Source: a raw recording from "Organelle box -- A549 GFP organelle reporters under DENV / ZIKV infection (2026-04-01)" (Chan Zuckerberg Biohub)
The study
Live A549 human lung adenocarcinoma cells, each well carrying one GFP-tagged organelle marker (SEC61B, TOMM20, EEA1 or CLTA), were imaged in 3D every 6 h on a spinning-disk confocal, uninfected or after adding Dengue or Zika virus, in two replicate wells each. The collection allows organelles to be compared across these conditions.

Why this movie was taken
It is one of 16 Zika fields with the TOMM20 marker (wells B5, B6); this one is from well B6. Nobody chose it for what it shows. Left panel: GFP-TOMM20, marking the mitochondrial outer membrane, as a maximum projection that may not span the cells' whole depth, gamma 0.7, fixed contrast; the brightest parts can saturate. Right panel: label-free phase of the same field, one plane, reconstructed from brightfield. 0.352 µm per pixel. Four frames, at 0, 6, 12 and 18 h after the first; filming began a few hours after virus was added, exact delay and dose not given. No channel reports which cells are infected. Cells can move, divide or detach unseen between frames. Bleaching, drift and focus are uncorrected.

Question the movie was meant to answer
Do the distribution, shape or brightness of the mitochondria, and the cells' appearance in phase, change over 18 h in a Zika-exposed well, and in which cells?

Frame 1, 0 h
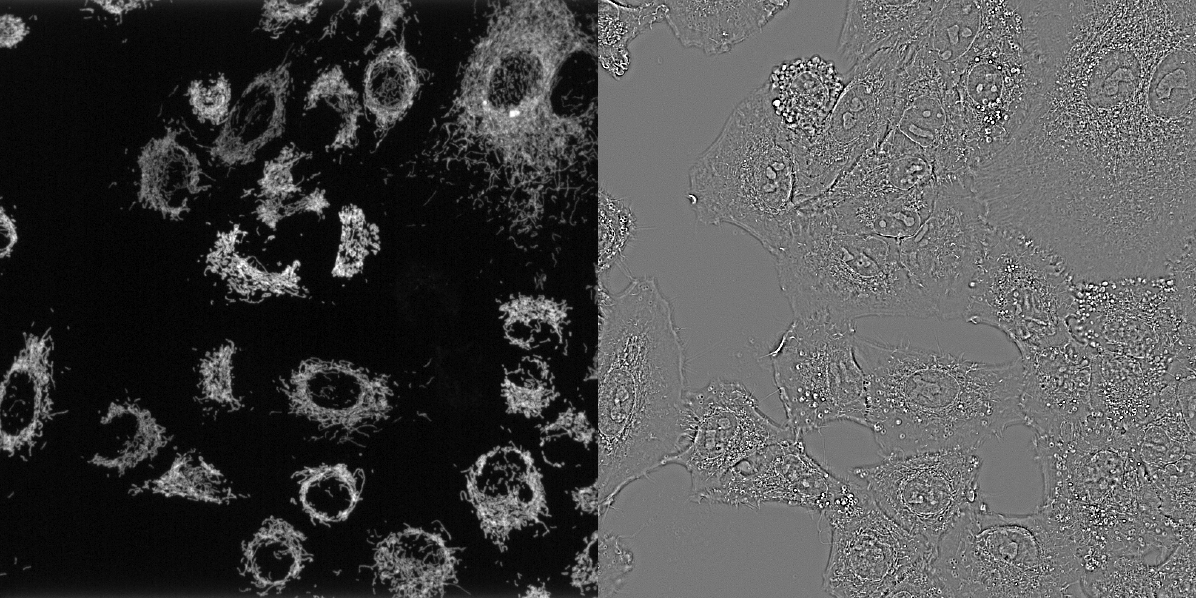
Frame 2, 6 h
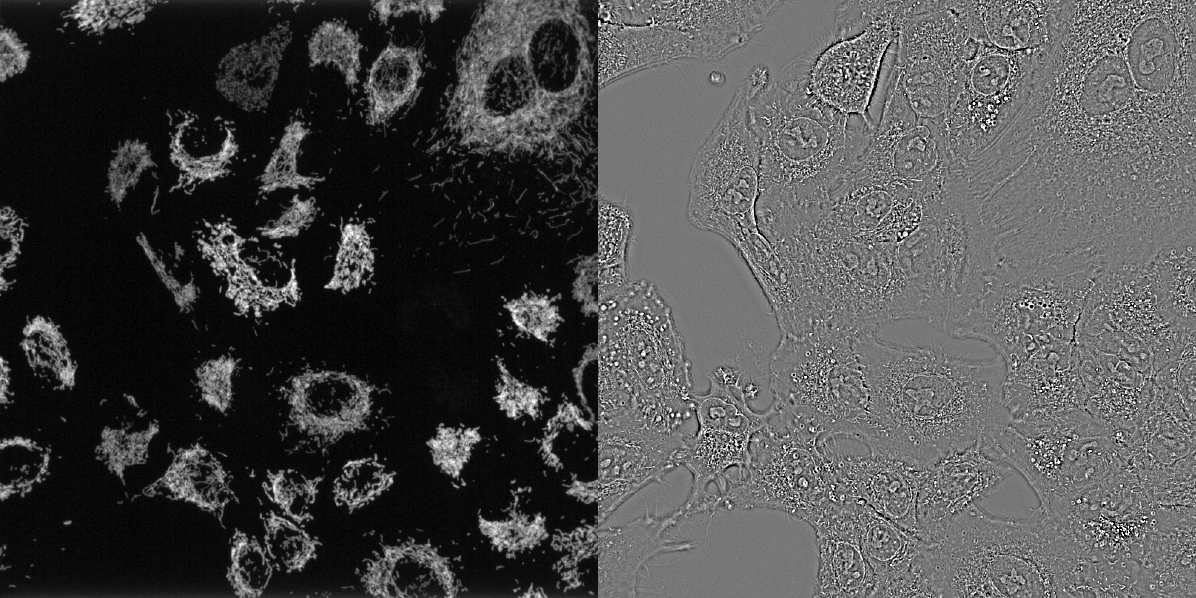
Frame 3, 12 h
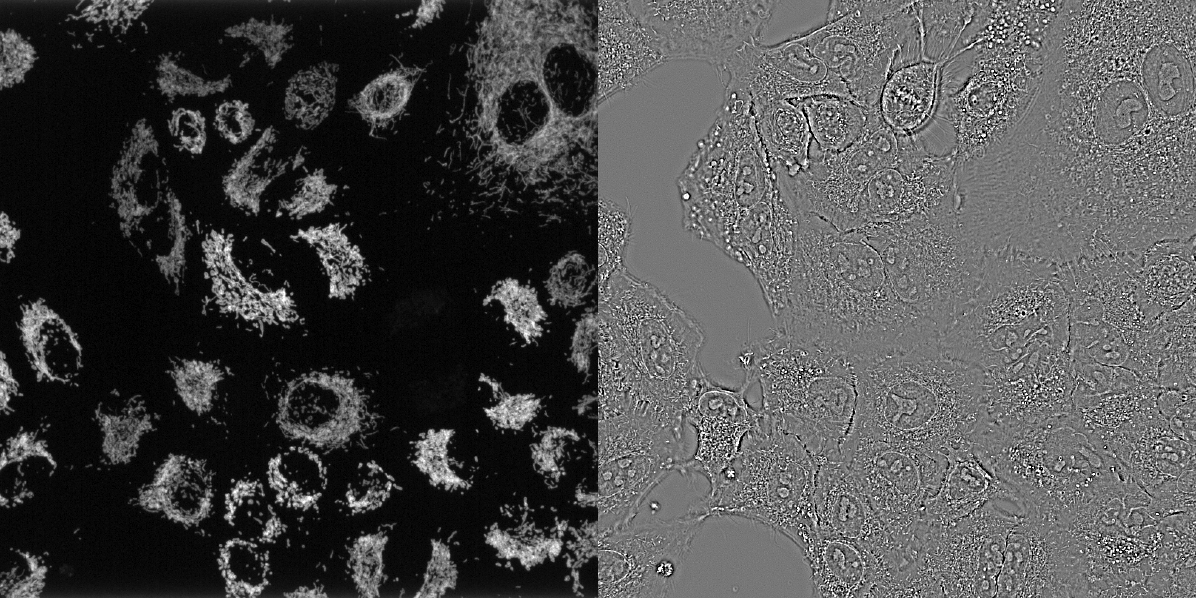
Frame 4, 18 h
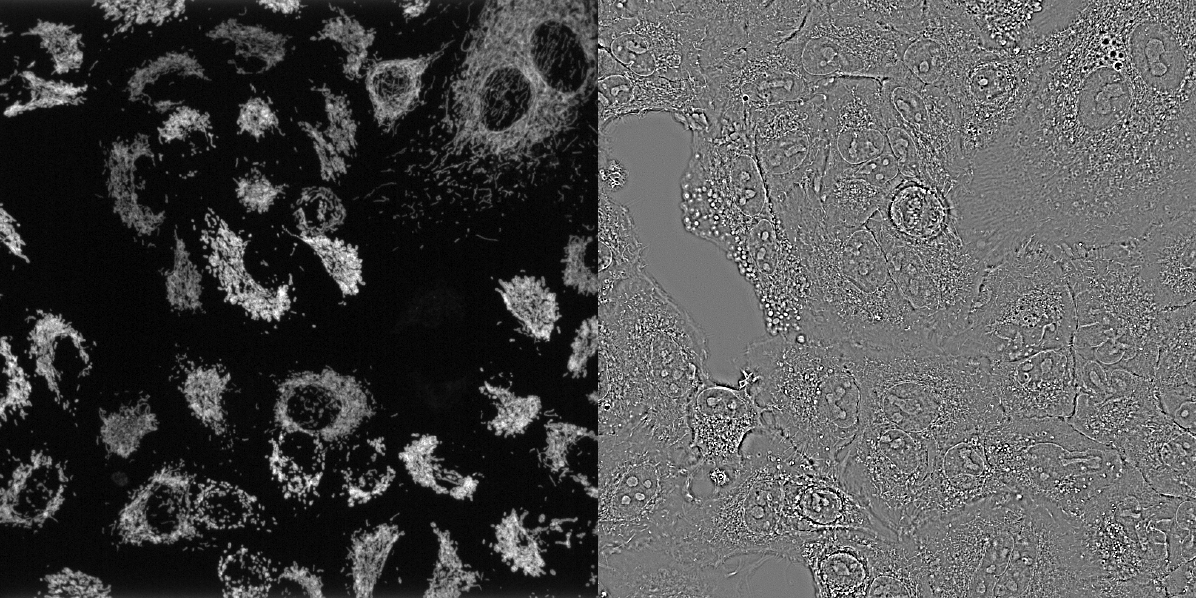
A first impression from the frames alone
Mitochondrial fragmentation confined to a small cluster of probably related cells, deepening over at least 6 h. Seen: joined threads around four nuclei at 6 h become separate rods and dots at 12 h and break up further by 18 h. The oval cell, which touches this group, keeps a dense ring. Known: fission outrunning fusion gives this pattern, and Zika has fragmented mitochondria in neural cells in other work. Inference: a boundary this sharp favours a cell-intrinsic or inherited state, or local viral spread, over a change in the whole well's medium or imaging. The two lower cells also contract by 18 h yet keep nuclear outlines and nucleoli, so mitosis had not begun.

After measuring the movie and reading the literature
Mitochondria break up together in four neighbouring cells
In one Zika-exposed well, two neighbouring lung cancer cells apparently became four, and over the next 12 hours the thread-like mitochondria of all four looked increasingly broken into rods and dots while five measured neighbours did not change in this way, but nothing in the recording shows whether any cell was infected.

What this claim most needs could not be tested: no channel marks infection, no frame shows a division, and the fluorescence is a projection without single planes. What remains is one event in four cells.

At 0 h two A549 cells lie side by side below a large oval cell, each with a continuous ring of mitochondrial threads around a big round nucleus. At 6 h four cells with smaller nuclei occupy the same place, so two divisions are likely. Integrated GFP per cell fell by only a third, not half, so it does not by itself prove division. By 12 h the threads are separate rods, and by 18 h short rods and dots.

In 4 of 4 cells, isolated pieces of 4 µm or less hold 2-6% of mitochondrial area at 6 h, 7-14% at 12 h and 16-23% at 18 h, from 0-1% in the two cells at 0 h. All five neighbours measured at 18 h stay at 2-5%. The pooled trend survives three thresholds, and crisp neighbours argue against focus or bleaching. Yet cells were hand-picked, an earlier segmentation did not separate the group, and dense neighbours cannot be resolved inside. Projection and packing may therefore exaggerate the boundary. 'Confined' is too strong: the oval cell also loses outlying threads, free pieces shorten field-wide, and widening is not special to the group.

The single usable uninfected field contains two neighbouring pairs with stubby mitochondria from the start. One such cell reaches 13%, within the group's 12 h range, but these cells do not worsen: 2-9% at 18 h. Field-wide, short pieces do not distinguish Zika, dengue and uninfected, and an unsupervised scan does not single out this cluster. None of five other movies repeats it. One of three other Zika fields shows broken mitochondria near later blebbed remains, compatible with virus damage but no proof.

The best reading, by inference, is a shared shift towards net fission in probable daughters of two adjacent cells (about 0.45), with infection as its cause at about 0.2. The strongest rival is ordinary variation made visible by sparse packing (about 0.35). Mitosis is unlikely, because nuclei and nucleoli persist. Ancestry and location cannot be told apart.

The record has no paper. Zika-linked fragmentation is known in neural cells and trophoblasts. Only the in-step timing within one cluster was not found in the searches. It would matter if tracked sisters, stained for virus afterwards, broke down together more often than unrelated neighbours.

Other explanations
1. Local Zika infection as the cause (about 0.2, inside the best explanation). For: fragmentation is reported in infected neural and trophoblast cells; one other Zika field has broken mitochondria near later blebbed remains. Against: no infection marker; field-wide short-object share does not differ from the uninfected field.

2. Ordinary variation in thin, sparsely filled daughter cells, where separate rods are easier to resolve in projection (about 0.35). For: uninfected pairs have stubby rods; uninfected windows reach 0.40, above the four-cell windows of 0.31-0.34; dense neighbours cannot be resolved inside. Against: the uninfected group is flat or falling (0.02-0.09 at 18 h) while the four rise to 0.16-0.23.

3. Early dying cells unrelated to virus (about 0.12). For: raised phase contrast in two of four at 18 h. Against: no blebbing or detachment within the film.

4. Mitotic fission (about 0.03). Against: nuclear outlines and nucleoli at 12 and 18 h; another probable daughter pair in the field stays compact.

5. Focus, bleaching, threshold or pure projection artefact (about 0.05). Against: crisp neighbours and three thresholds. Links outside the projected depth remain possible.

Best explanation plus rivals 2-5 sum to 1.

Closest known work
NEAREST OPENED: PMC7785723 (passages read). Same: Zika-infected human cells show short rods and swollen puncta in place of networks, in envelope-positive cells, with lower MFN2. Differs: fixed neural stem and glioblastoma cells at 24 h, infection identified.
- PMC10539660 (passages read). Same: round, shortened mitochondria in infected JEG-3 trophoblasts from 4 h; NS4A raises DRP1 S616 phosphorylation. Differs: transfected marker, multiplicity 10, other cell type.
Left as new: only the in-step timing within one probable family cluster of live A549 cells, one event, infection unknown.
- Opening only: PMC4696832 (dengue protease cleaves mitofusins); PMC13106158 (Zika, HTR-8 mitochondria); PMC12474462 (electron-microscopy scoring); PMC12322191 (unequal mitochondrial segregation in C. elegans sisters).
- PMC12713146 (opened with a word search, no match for mitochondria or A549).

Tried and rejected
- The first ridge segmentation split dense networks into false fragments (oval 0.33-0.38 short area at later times) and did not separate the group. It was replaced after seeing this, so the choice of method was not blind. The replacement passed the visible positive case, the group at 18 h against 0 h.
- A 30-pixel window scan gave similar or higher scores in other movies, and its top window in this field was the giant cell's sparse periphery (0.36), not the group. It does not discriminate.
- Field-wide short-object share at 18 h does not separate conditions: Zika 0.043-0.056 (4 fields), dengue 0.041 (1), uninfected 0.044 (1). At 0 h the uninfected field is highest, 0.066.

